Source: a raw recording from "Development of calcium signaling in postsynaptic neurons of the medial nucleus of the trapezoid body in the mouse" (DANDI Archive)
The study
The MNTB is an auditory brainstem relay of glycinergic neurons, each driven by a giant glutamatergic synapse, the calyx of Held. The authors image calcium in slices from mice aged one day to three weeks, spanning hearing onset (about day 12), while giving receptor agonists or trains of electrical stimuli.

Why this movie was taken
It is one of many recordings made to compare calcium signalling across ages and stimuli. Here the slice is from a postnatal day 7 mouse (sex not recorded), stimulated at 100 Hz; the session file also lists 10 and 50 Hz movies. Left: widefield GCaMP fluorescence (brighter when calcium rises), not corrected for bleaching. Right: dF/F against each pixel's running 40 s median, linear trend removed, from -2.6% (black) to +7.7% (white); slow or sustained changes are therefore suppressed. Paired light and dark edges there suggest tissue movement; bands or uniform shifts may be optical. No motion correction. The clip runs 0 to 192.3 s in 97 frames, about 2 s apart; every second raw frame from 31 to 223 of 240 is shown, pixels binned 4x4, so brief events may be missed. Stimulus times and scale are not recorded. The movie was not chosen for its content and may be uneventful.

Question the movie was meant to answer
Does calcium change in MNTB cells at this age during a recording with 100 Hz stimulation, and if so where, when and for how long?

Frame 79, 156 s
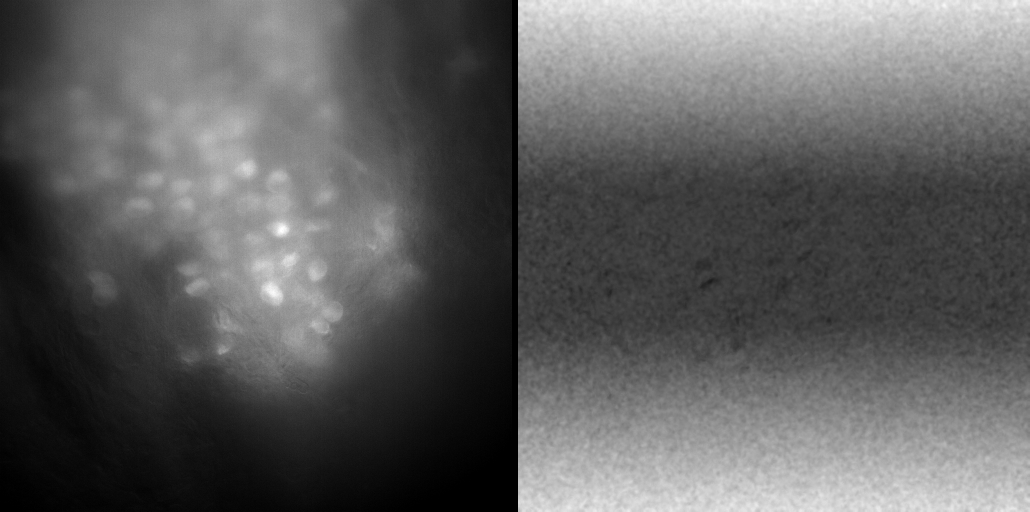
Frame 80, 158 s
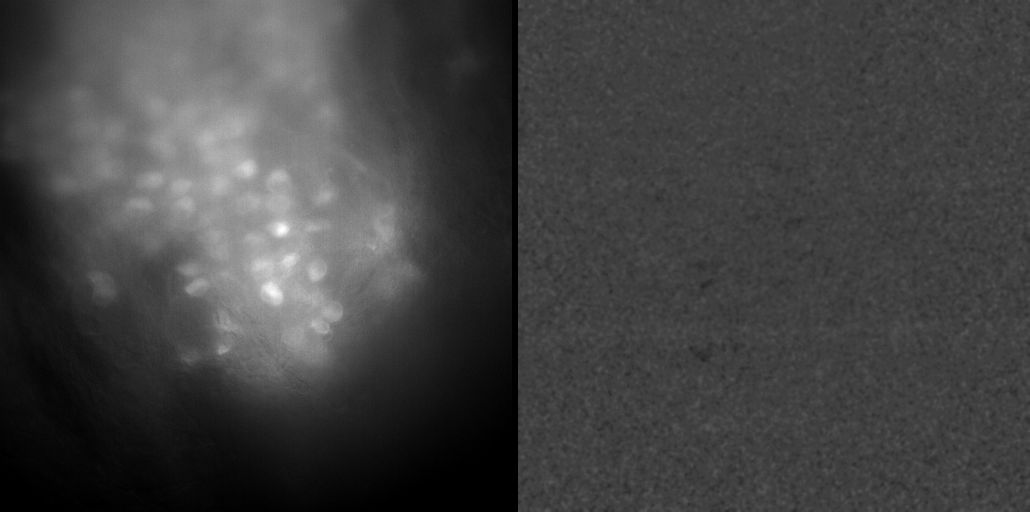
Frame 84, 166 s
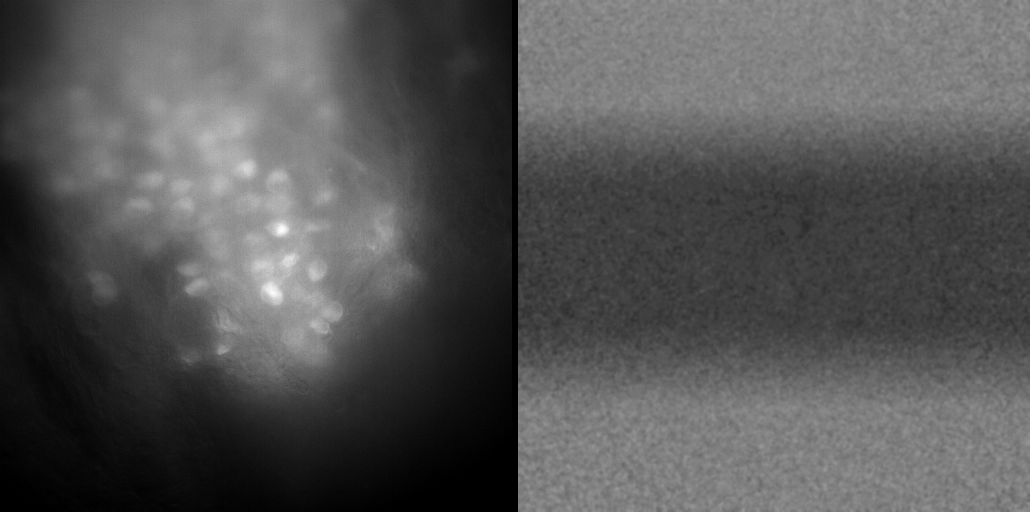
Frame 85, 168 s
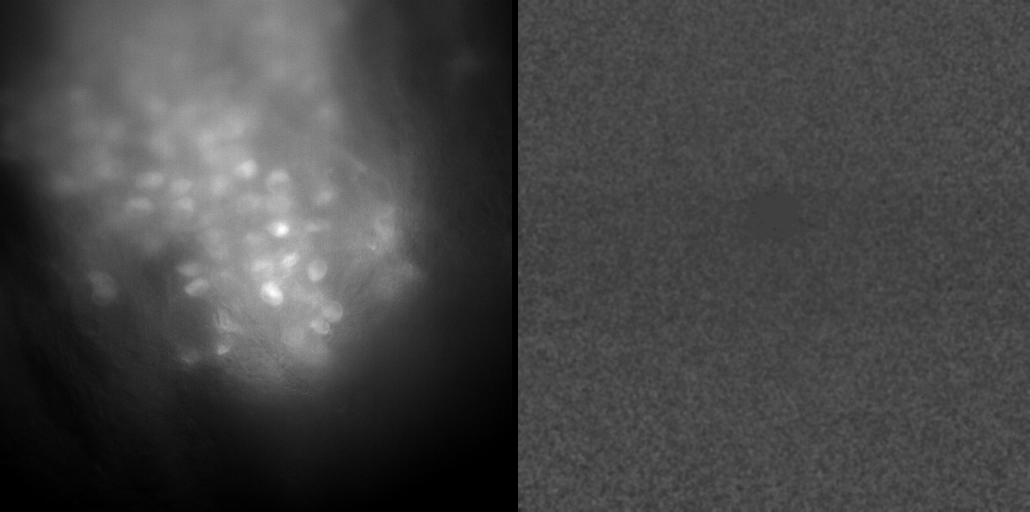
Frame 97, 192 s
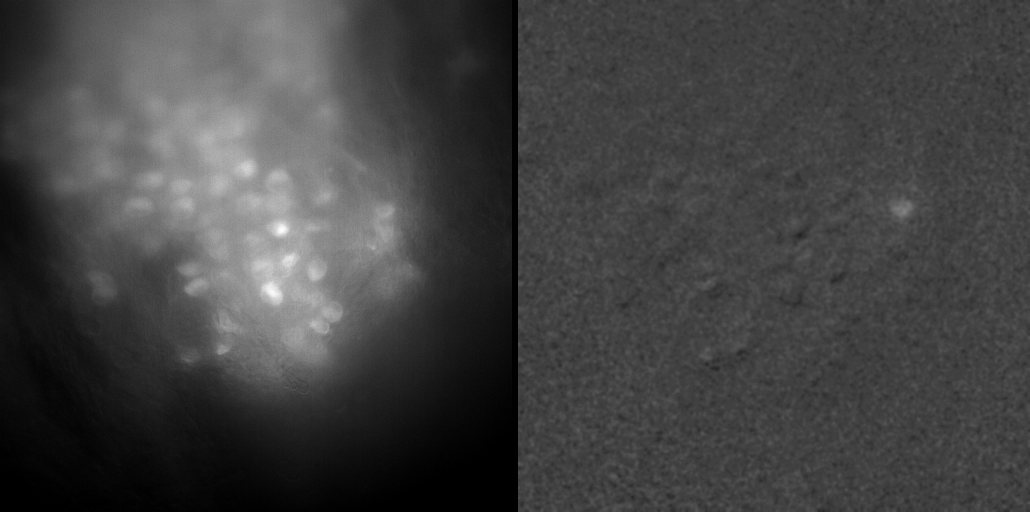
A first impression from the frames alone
One cell rises alone in calcium from 180 s and holds a plateau. Seen: the field is quiet in dF/F, then a faint spot at 180 s becomes a bright cell-sized body by 182-186 s. It has no dark partner, and its neighbours show only weak motion relief. Earlier measurement in the GCaMP image put it nearly 6% above its surroundings, still raised at 192 s, so the dimming in dF/F is at least partly the running median. Established: a brief synaptic transient should clear within seconds. Inference: the 4-6 s rise and plateau fit store release, sustained depolarisation, a glial-type signal, or loss of calcium control. Because it begins about 90 s after the group response, delayed calcium deregulation after a glutamate load is possible, although this cell showed no clear rise then. A fluorescent particle settling into focus is the main non-biological rival.

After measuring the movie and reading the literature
One brainstem cell brightens alone and stays bright
In a brain slice from a one-week-old mouse, one dim cell brightened within about four seconds, some 90 seconds after its neighbours' group response, and stayed bright for the last 8 seconds of the clip; one cell in a second mouse did so before any group response, and loss of calcium control in a stressed cell is the likeliest but untested explanation.

What cannot be tested comes first. There is no viability stain, cell-type marker, drug or electrical record, the stimulus time is not stored, and the clip ends while the cell is still bright. Cause and mechanism are therefore inference.

What is seen is firm. One cell-sized spot in this P7 slice begins to brighten at 180 s, is nearly full by 184 s and stays level to 192 s, about 6.5% above its previous ratio to the surround. Of 53 other bright spots, none changes by even 1% then. The fall in dF/F comes from the running median. Movement is below half a pixel, neighbours keep their sharpness, and shift plus defocus terms explain only 27% of the change. A faint oval was there beforehand, so a dim cell becoming bright is likelier than an arriving particle. That oval is soft-edged and merges with a brighter patch, and the centre moves about 2 px during the rise.

The deeper cells brighten together at about 92-94 s, and other recordings respond at the same frame, which suggests the train came then. The lone cell shows no rise above its surround, although diffuse light could hide a small one.

One of five other movies shows something similar. In rec_16244204, another P7 animal, one of 44-46 detected cells rises before the group response and holds about 8% for some 50 s before partly falling. Its steepest steps fall at lamp changes, but it starts before them, outlasts them and is alone in doing so. This one cell argues against an immediately preceding train being necessary. Against a general stimulus-free account, most other sustained risers in the two movies begin at or after the group response. Two of those ramps may be focus drift. A stimulus after-effect thus keeps about 20%.

The source paper averages 8-12 cells per slice, and the passages read mention no such cell. The nearest print is the GCaMP-filled neuron of neonatal cortical slices, tonically bright, associated with cell death and silent to stimuli in 39 of 39 cases. The main cell could be the beginning of that state, about 45%; but it does not swell. A reversible plateau has about 22%.

The remainder as new is small: an onset caught in one cell, with one partial match. The remaining raw frames, the slice's 10 and 50 Hz movies and a propidium iodide stain would decide. Return to baseline with normal later responses would favour physiology; dye entry would confirm injury.

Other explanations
1. Reversible physiological plateau (burst firing, depolarisation, store release), about 22%. For: fast rise, partial fall of A. Against: flat within about 0.25% for 8 s. Untested: no electrical record; 2 s sampling cannot resolve spikes.
2. Delayed calcium deregulation or after-effect of the train, about 20%. For: most other sustained risers start at or after the group response: cells B-E in rec_16244204, with one falling back and then climbing again, and two in the main movie, at (177,277) and (288,271). Neighbour sharpness does not fall around D and E. Against: cell A starts earlier, and the main cell shows no rise above its surround at the response. Around B and C sharpness falls 12% and 7%, so those ramps may be focus drift. Earlier 10/50 Hz trains remain a possible load.
3. Non-neuronal cell, about 8%. GlyT2-Cre drives the indicator, but Cre activity is of unknown level.
4. Particle coming into focus or other optical change, about 5%. Against: checks. Not nil: bright patch adjacent, centroid shift.

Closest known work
PMC11232372 (opened by passages), nearest: P8-12 mouse neocortical slices, GCaMP6s; tonically bright GCaMP-filled neurons associated with propidium iodide staining; 0 of 39 responded to NMDA puffs or 4-AP activity. Same: neonatal slice, sustained bright cell. Different: cortex, two-photon, viability stain, cells already bright. Left as new: the switch itself caught in one MNTB-field cell, and in one cell of a second animal, without proof that it is the same state.
PMC9313431 (not opened, abstract): delayed calcium deregulation in cultured neurons under 100 uM glutamate.
PMC11466074: not in the open collection.
PMC13679670 (source, opened by passages): averaged evoked responses.

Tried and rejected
Running median: causes the dF/F dimming, not the rise. Motion or defocus: tested, explains at most 27% of the change. Excerpting: every second raw frame with 4x4 binning cannot create a step held in six successive shown frames, but can hide fast oscillation, and cutting off raw frames 224-240 hides the end. Projection: widefield light mixes depths, so the true cell amplitude and any small response are uncertain. Cells were not averaged here. Isolated blobs in 16244207 and 16244089 coincide with large shifts. Late rise in 16244164 too faint and unfinished. Focus drift could make the slow ramps of B and C, so they do not carry the claim. A spot near (276,220) in rec_16244204 also ended up +2.2%; it was not traced. Searches for MNTB or auditory-brainstem plateaus found no match.

